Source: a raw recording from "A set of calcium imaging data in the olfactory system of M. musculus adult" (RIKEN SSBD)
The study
Two-photon GCaMP imaging in living adult mice of sensory neurons, their axon terminals in glomeruli, and mitral/tufted cells, comparing activity during nasal airflow (natural breathing, artificial sniffing or continuous flow) and during odors.

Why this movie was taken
It is one of a series of short scans of the dorsal olfactory bulb in an anesthetized mouse, showing mitral/tufted cell dendrites in glomeruli with GCaMP3 (brighter when calcium rises). No odor is listed; sniff times and airflow condition are unknown. Both panels show the same 509 x 56 µm strip, 0.66 µm per pixel, enlarged 3x. Top, gray: lightly smoothed fluorescence, fixed contrast. Bottom: dF/F after 5 µm blur; black no change, red +12%, yellow +32%, white +60% or more, blue -10%, cyan -20%. The baseline is the whole-movie mean, not a resting period, so colors are relative; detector offset was not subtracted. There are 120 frames, 0.061 s apart, from 0.0 to 7.3 s, without motion or bleaching correction. No structure is labelled in the frames.

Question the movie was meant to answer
Without a listed odor, does the dendritic calcium signal change over time, and if so where and with what timing?

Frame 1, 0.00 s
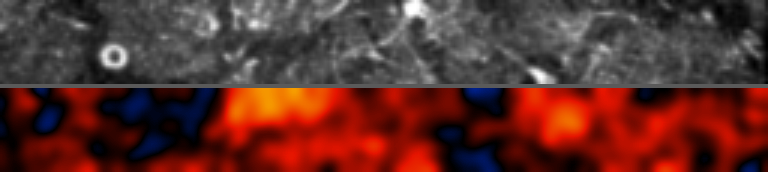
The dendrites here belong to mitral and tufted cells, the output neurons of the olfactory bulb. Each typically sends one apical tuft into a single glomerulus [PMC7485133], where axons of sensory neurons sharing one odorant receptor release glutamate onto it. Periglomerular and short-axon cells shape that input, and tufts excite one another through glutamate spillover and gap junctions. Depolarization opens calcium channels and NMDA receptors, so GCaMP3 brightens, trailing the electrical activity by a fraction of a second. In other work, airflow alone can drive this circuit, partly because sensory neurons respond to mechanical force [PMC7378796]; in rats, spontaneous firing also persists when much of the sensory nerve is silenced [PMC3166066]. The recording asks whether glomeruli fluctuate without a listed odor, and whether they do so together.

The strip cuts through fine dendritic neuropil with branching processes and a few bright cell bodies, probably tufted cells near the glomeruli; one is a ring, as expected when GCaMP is excluded from the nucleus. Calcium is already uneven: one glomerulus-sized patch left of center and a smaller one right of center sit about 15–25% above their movie means, while neuropil near the ring-shaped cell and a gap between the patches lie close to theirs. Probably some tufts are active or still decaying from earlier input, though bleaching could also raise early values.

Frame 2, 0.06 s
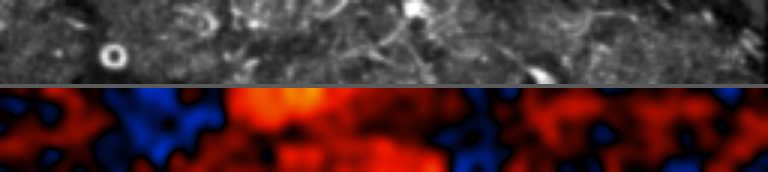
The tufts in the large patch left of center still hold raised calcium, about 15–20% above their movie mean at its core, as expected if they were recently active: GCaMP3 needs roughly 0.2 s to dim (222 ms in beating heart cells [PMC4630588]), so a real signal should outlast a 61 ms step. The neuropil near the ring-shaped cell slips just below its mean. That contrast between neighbors persisting argues for differences between glomeruli rather than noise.

The smaller patch right of center dims faster, from about 14% to 6% on average across some 40 µm, and much of the right half falls with it, from about 7% to 3%. A drop shared by so much neuropil exceeds the 1–2% frame noise, and the tissue shifts by less than 0.1 µm in plane, so noise or a sideways shift is unlikely to produce it. These tufts are probably clearing calcium after an input that ended about when the recording began. The speed fits the sensor only if their true rest lies well below the movie mean, which this baseline allows. One step cannot show a trend.

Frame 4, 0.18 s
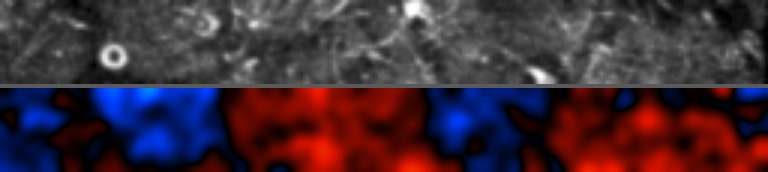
The tufts left of center are probably losing calcium as earlier input wanes. The patch's strongest part falls over two successive frames, from about 15% above its movie mean to 8% and then 5%, while its lower part fades less. Pumps and exchangers would clear calcium as GCaMP3 releases it. A drop this quick fits the sensor if true rest lies below the movie mean, as it may.

The patch keeps sharp borders with the neuropil around the ring-shaped cell and with the gap beyond the bright cell body, both now further below their means. It spans about 130 µm, whereas mouse glomeruli have a median diameter near 78 µm [PMC12686850], so it probably includes more than one glomerulus rather than the single one I first suggested.

Tufts in the right half bottom out near their mean at 0.12 s and then climb to about 4% above it, with spots near 10%. Such a turn is too small to call an event, but this recovery while the left patch fades argues against bleaching alone.

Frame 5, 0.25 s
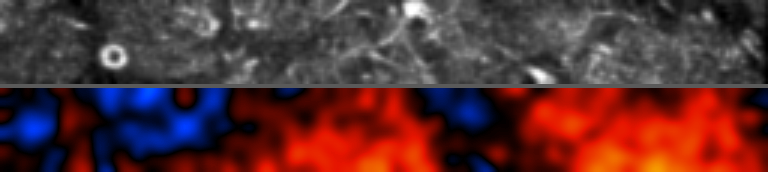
The tufts in the right half begin a calcium rise. Their dendrites go from about 4% above the movie mean to 12%, and up to 20% in places, across some 150 µm, wide enough to include more than one glomerulus. The part of the left patch toward the bright cell body brightens in the same frame, from about 6% to 10%, while its far edge dims. That rebound weakens my earlier reading of the left patch as simply losing calcium, and suggests its two ends belong to different glomeruli.

A near-simultaneous rise in separated areas suggests shared drive, such as sensory axons releasing glutamate during airflow or a spontaneous network burst, but the sniff times are unknown. Bleaching cannot brighten tissue, and a focus change is unlikely because the ring-shaped cell keeps its brightness and the tissue shifts by only about 0.1 µm. The neuropil around the ring-shaped cell stays largely below its mean and the gap partly does, so any input is not reaching all dendrites equally. If the signal is real, it should fade over about 0.2 s as GCaMP3 releases calcium.

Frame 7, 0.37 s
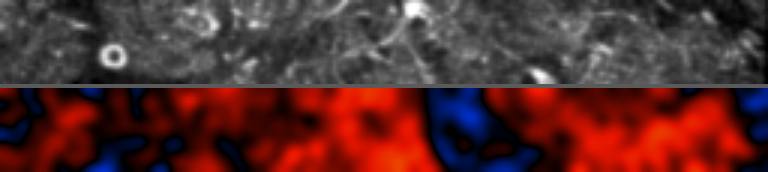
The tufts on both sides of the gap share a brief bout of input. Calcium peaks in both areas in the same frame, about 14% above the movie mean at 0.31 s with cores above 20%, then falls together to about 8–10%. The fall is quick but fits GCaMP3 releasing calcium if true rest lies below the movie mean. Probably one volley of glutamate reached both, since tissue movement of about 0.1 µm or less is too small to brighten so much neuropil.

The neuropil beside the ring-shaped cell follows a different course, rising over both steps from about 3% below its mean to about 3% above, still gaining while the other tufts dim. A uniform brightness change cannot do that. These dendrites may receive input later, so my earlier suggestion that input was bypassing them was premature. The gap briefly brightens, then drops below its mean again, keeping a sharp border with the left patch.

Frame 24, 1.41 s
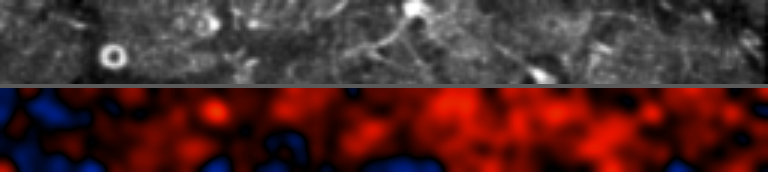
The tufts of the right half now pulse in a rhythm, while other glomeruli fire separate transients. Calcium there peaks near 0.67, 0.98 and 1.35 s, after the 0.31 s peak, and falls to near its mean between. Spacing of about 0.35 s fits breathing under anesthesia, 2–4 Hz in other work, where most tufted cells lock to sniffs even without odor [PMC7378796].

Tufts at the far left rise alone from 0.67 s to about 11% above their mean at 0.86 s, over 25% at the core, and fade by 1.1 s. The tufts beside the ring-shaped cell then produce the largest transient: across about 60–70 µm, plausibly one glomerulus, they climb from 3% at 0.92 s to 16% at 1.10 s, with a core above 25%, then decay to about 4% by 1.41 s. A fast rise and 0.3 s decay fit a volley of glutamate followed by calcium clearance.

The former gap beside the bright cell body peaks with it and stays about 8% up, so calling it a gap without input was wrong. The right half dips meanwhile, and the ring-shaped cell itself barely changes, so neither uniform brightening nor a focus shift explains the pattern.

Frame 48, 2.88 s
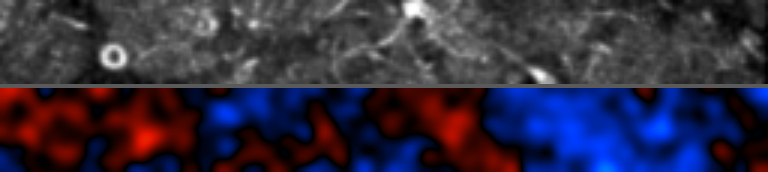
The right-half tufts keep pulsing at the same pace on a sinking baseline. Calcium peaks near 1.66, 1.96, 2.33 and 2.70 s, each about 3–5% above the movie mean, with troughs between that deepen to about 5% below. The low value at 2.88 s is therefore the bottom of one cycle, but the average has also fallen since 1.41 s. Bleaching is a weak explanation, because the ring-shaped cell keeps its brightness; waning background drive is more likely.

Other glomeruli follow their own courses. Tufts beside the larger bright cell body stay 5–9% up until 1.66 s, then drop below their mean within about 0.2 s, as if a sustained drive ended. In the upper part of the left patch, about 30 µm of neuropil lights up by 15% at 2.39 s, 25% at its core, and fades by 2.6 s; a local volley of input is likely, in the place that was brightest when the recording began.

The tufts around the ring-shaped cell rise to about 7% at 1.90 s, then lie below their mean until 2.76 s and barely exceed it at 2.88 s, too little to call renewed input.

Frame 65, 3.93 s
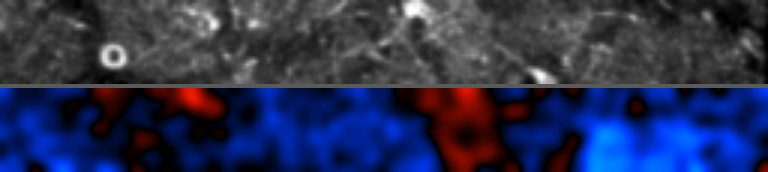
The tufts above the smaller bright cell body are the strongest part of the breathing-rate rhythm. Across about 40–50 µm they go from 7% below the movie mean at 3.62 s to 12% above at 3.80 s and back to 4% below by 3.93 s, one cycle after peaks at 3.06 and 3.43 s. A rise and fall of about 0.15 s each fits a small volley of glutamate per breath, with GCaMP3 still fading when the next arrives. The cell body shifts by only about 0.2 µm and barely dims, so tissue movement is unlikely to create the swing.

Tufts farther right follow the same beat with smaller peaks and end about 7% below their mean at this trough. They need not share a glomerulus, but their input is timed together.

Dendrites near the larger bright cell body behave differently, staying about 2–7% up from 2.88 to 3.43 s, dipping below their mean near 3.7 s, and returning to 3–4% at 3.80–3.93 s. Tufts around the ring-shaped cell stay within a few percent of their mean. More of the strip lies below its mean at 3.93 s mainly because the rhythm is at a trough, on a slowly declining level.

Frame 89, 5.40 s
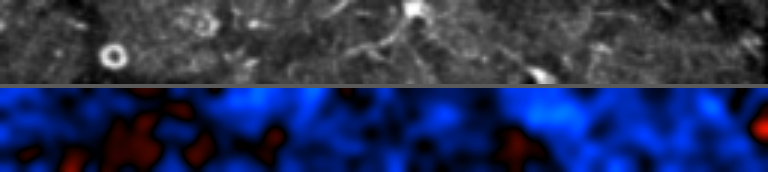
Tufts beside the larger bright cell body produce a discrete transient while the rest of the strip is low. Across about 50 µm, probably one glomerulus, calcium climbs from 3% below the movie mean at 4.41 s to 9% above at 4.54 s, over 15% at its core, and returns to the mean by 4.72 s. The sharp edge, fast rise and slower fall fit a volley of glutamate onto one set of tufts; it brightens the same neuropil that rose near 1.1 s.

The right half keeps its rhythm, with peaks near 4.11, 4.47, 4.78 and 5.15 s. Its deepest trough, about 9% below the mean, comes at 4.66 s, and 5.40 s is close to another.

Tufts beside the ring-shaped cell rise twice, to about 6% at 4.23 s and 4% at 5.28 s, each roughly 0.12 s after a right-half peak. The delay suggests the same breath reaching them at a later phase, as glomeruli can do, though the second rise is small. The nearby second cell is also brighter at 4.1–4.2 s, by about 10%, perhaps because its tuft lies there. Stable brightness in the first ring-shaped cell argues against bleaching or a focus shift behind the decline.

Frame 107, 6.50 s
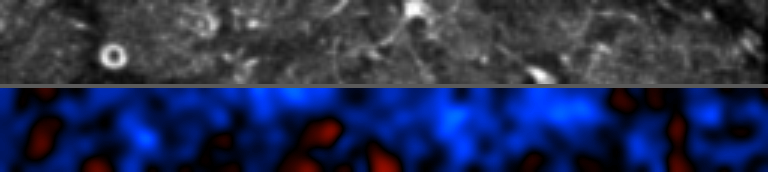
The tufts remain in a low-calcium state, yet the breathing-rate rhythm continues through it. The right half peaks near 5.52, 5.88 and 6.25 s, rising only to about its movie mean, and falls 6–8% below at 5.76, 6.07 and 6.44 s. The peak at 6.25 s lifts tufts at the far right most, to about 3% above their mean on average; the frame at 6.50 s comes just after a trough. A steady beat on a lower level suggests that background drive has waned while each breath still delivers a small volley. Bleaching would dim the ring-shaped cell too, and it does not.

Tufts beside the ring-shaped cell rise at 5.64 and 6.01 s, about 0.12 s after right-half peaks and one and two cycles after their 5.28 s rise. This repetition strengthens the reading that they follow the same rhythm at a later phase, although their peaks are only 2–5% above the mean, and by 6.50 s they are about 4% below it.

The upper left patch brightens alone by about 10% at 5.95 s. Tufts beside the larger bright cell body reach their lowest level, about 9% below, at 6.07 s.

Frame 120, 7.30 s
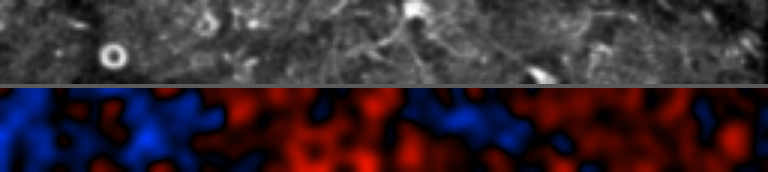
Tufts at the far left fire a discrete transient on their own. Across about 50 µm, probably one glomerulus, calcium jumps from 3% below the movie mean at 6.56 s to 6–8% above at 6.62–6.68 s, with parts near 15%, holds until 6.80 s, and falls below the mean by 7.05 s. Most other tufts stay at or below their means as it lasts, so a volley restricted to one glomerulus is likely. The same neuropil fired alone near 0.86 s.

The rhythm also continues. Tufts left of the larger bright cell body reach about 4–5% at 6.99 s, fall back by 7.17 s and return to 4% at 7.30 s, in step with right-half peaks near 6.62, 6.99 and 7.30 s. The jump above the smaller cell body, from 11% below its mean at 7.11 s to 2–4% above at 7.24–7.30 s, is the rising phase of this cycle, so it cannot show a lasting recovery. The neuropil just right of the ring-shaped cell stays below its mean throughout, so the change is not uniform.

Without a listed odor, dendritic calcium changes in two ways: a breathing-rate beat in some glomeruli, and brief, separate transients in others.

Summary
Mitral and tufted cells extend dendritic tufts into glomeruli, where sensory axons release glutamate and local interneurons shape its timing. Depolarization lets calcium in, and GCaMP3 reports this after a delay.

Two kinds of activity appear. The right half, and more weakly the left patch, pulses about every 0.35 s (2.86 Hz) from start to end, over about 20 cycles. Separate glomeruli also fire brief transients: the far left near 0.86 and 6.7 s, tufts beside the ring-shaped cell at 1.10–1.17 s, tufts beside the larger bright cell body at 1.10–1.17 and 4.54 s, and the upper left patch at 2.39 s. Average calcium sinks over the first 4–5 s, and part of the strip recovers by the end.

The rate lies within the 2–4 Hz breathing range of anesthetized rodents [PMC7378796]. Small in-plane shifts of about 0.1 µm recur at the same rate, but they are present where the calcium rhythm is weak, and the ring-shaped cell does not pulse. Tissue movement alone is therefore a poor explanation. The falls fit GCaMP3's decay if true rest lies below the movie mean.

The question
Yes, the dendritic signal changes without a listed odor, and both place and timing can be given. The rhythm is strongest above the smaller bright cell body, swinging about 5% either side of its average, several times weaker in the left patch, and weak beside the ring-shaped cell. The transients last about 0.2–0.5 s, span about 30–70 µm and occur at different times, as expected of single glomeruli (median diameter 78 µm [PMC12686850]). The other strip recording shows the same rate, also confined to part of its tissue. No sniff record is available, so the link to airflow is inferred. In rats, respiratory synchrony survived block of much of the sensory nerve [PMC3166066], so the rhythm need not come only from the nose.

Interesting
1. Ring-cell tufts do not simply oppose the right half. Mostly they are independent of it, but from about 4.9 to 6.3 s they follow the rhythm roughly 0.1 s late. Different glomeruli may receive each breath at different phases. Confidence: moderate for the delay, low for its cause. Test: record respiration, align many cycles, and add a calcium-independent red marker.

2. The rhythm continues while its average level falls. Two cell bodies keep their brightness within about 1–2% from the start to the end of the recording, so bleaching or steady focus drift is unlikely; loss of tonic drive is more plausible. Confidence: moderate. Test: make longer recordings at several laser powers, then block nasal airflow while breathing continues through a tracheal tube.

3. The far-left tufts and those beside the larger bright cell body fire transients without the strong rhythm. Their drive may be spontaneous glomerular bursts rather than airflow. Confidence: moderate for separate events, low for the source. Test: block fast glutamate receptors locally, and compare with open and closed nostrils.

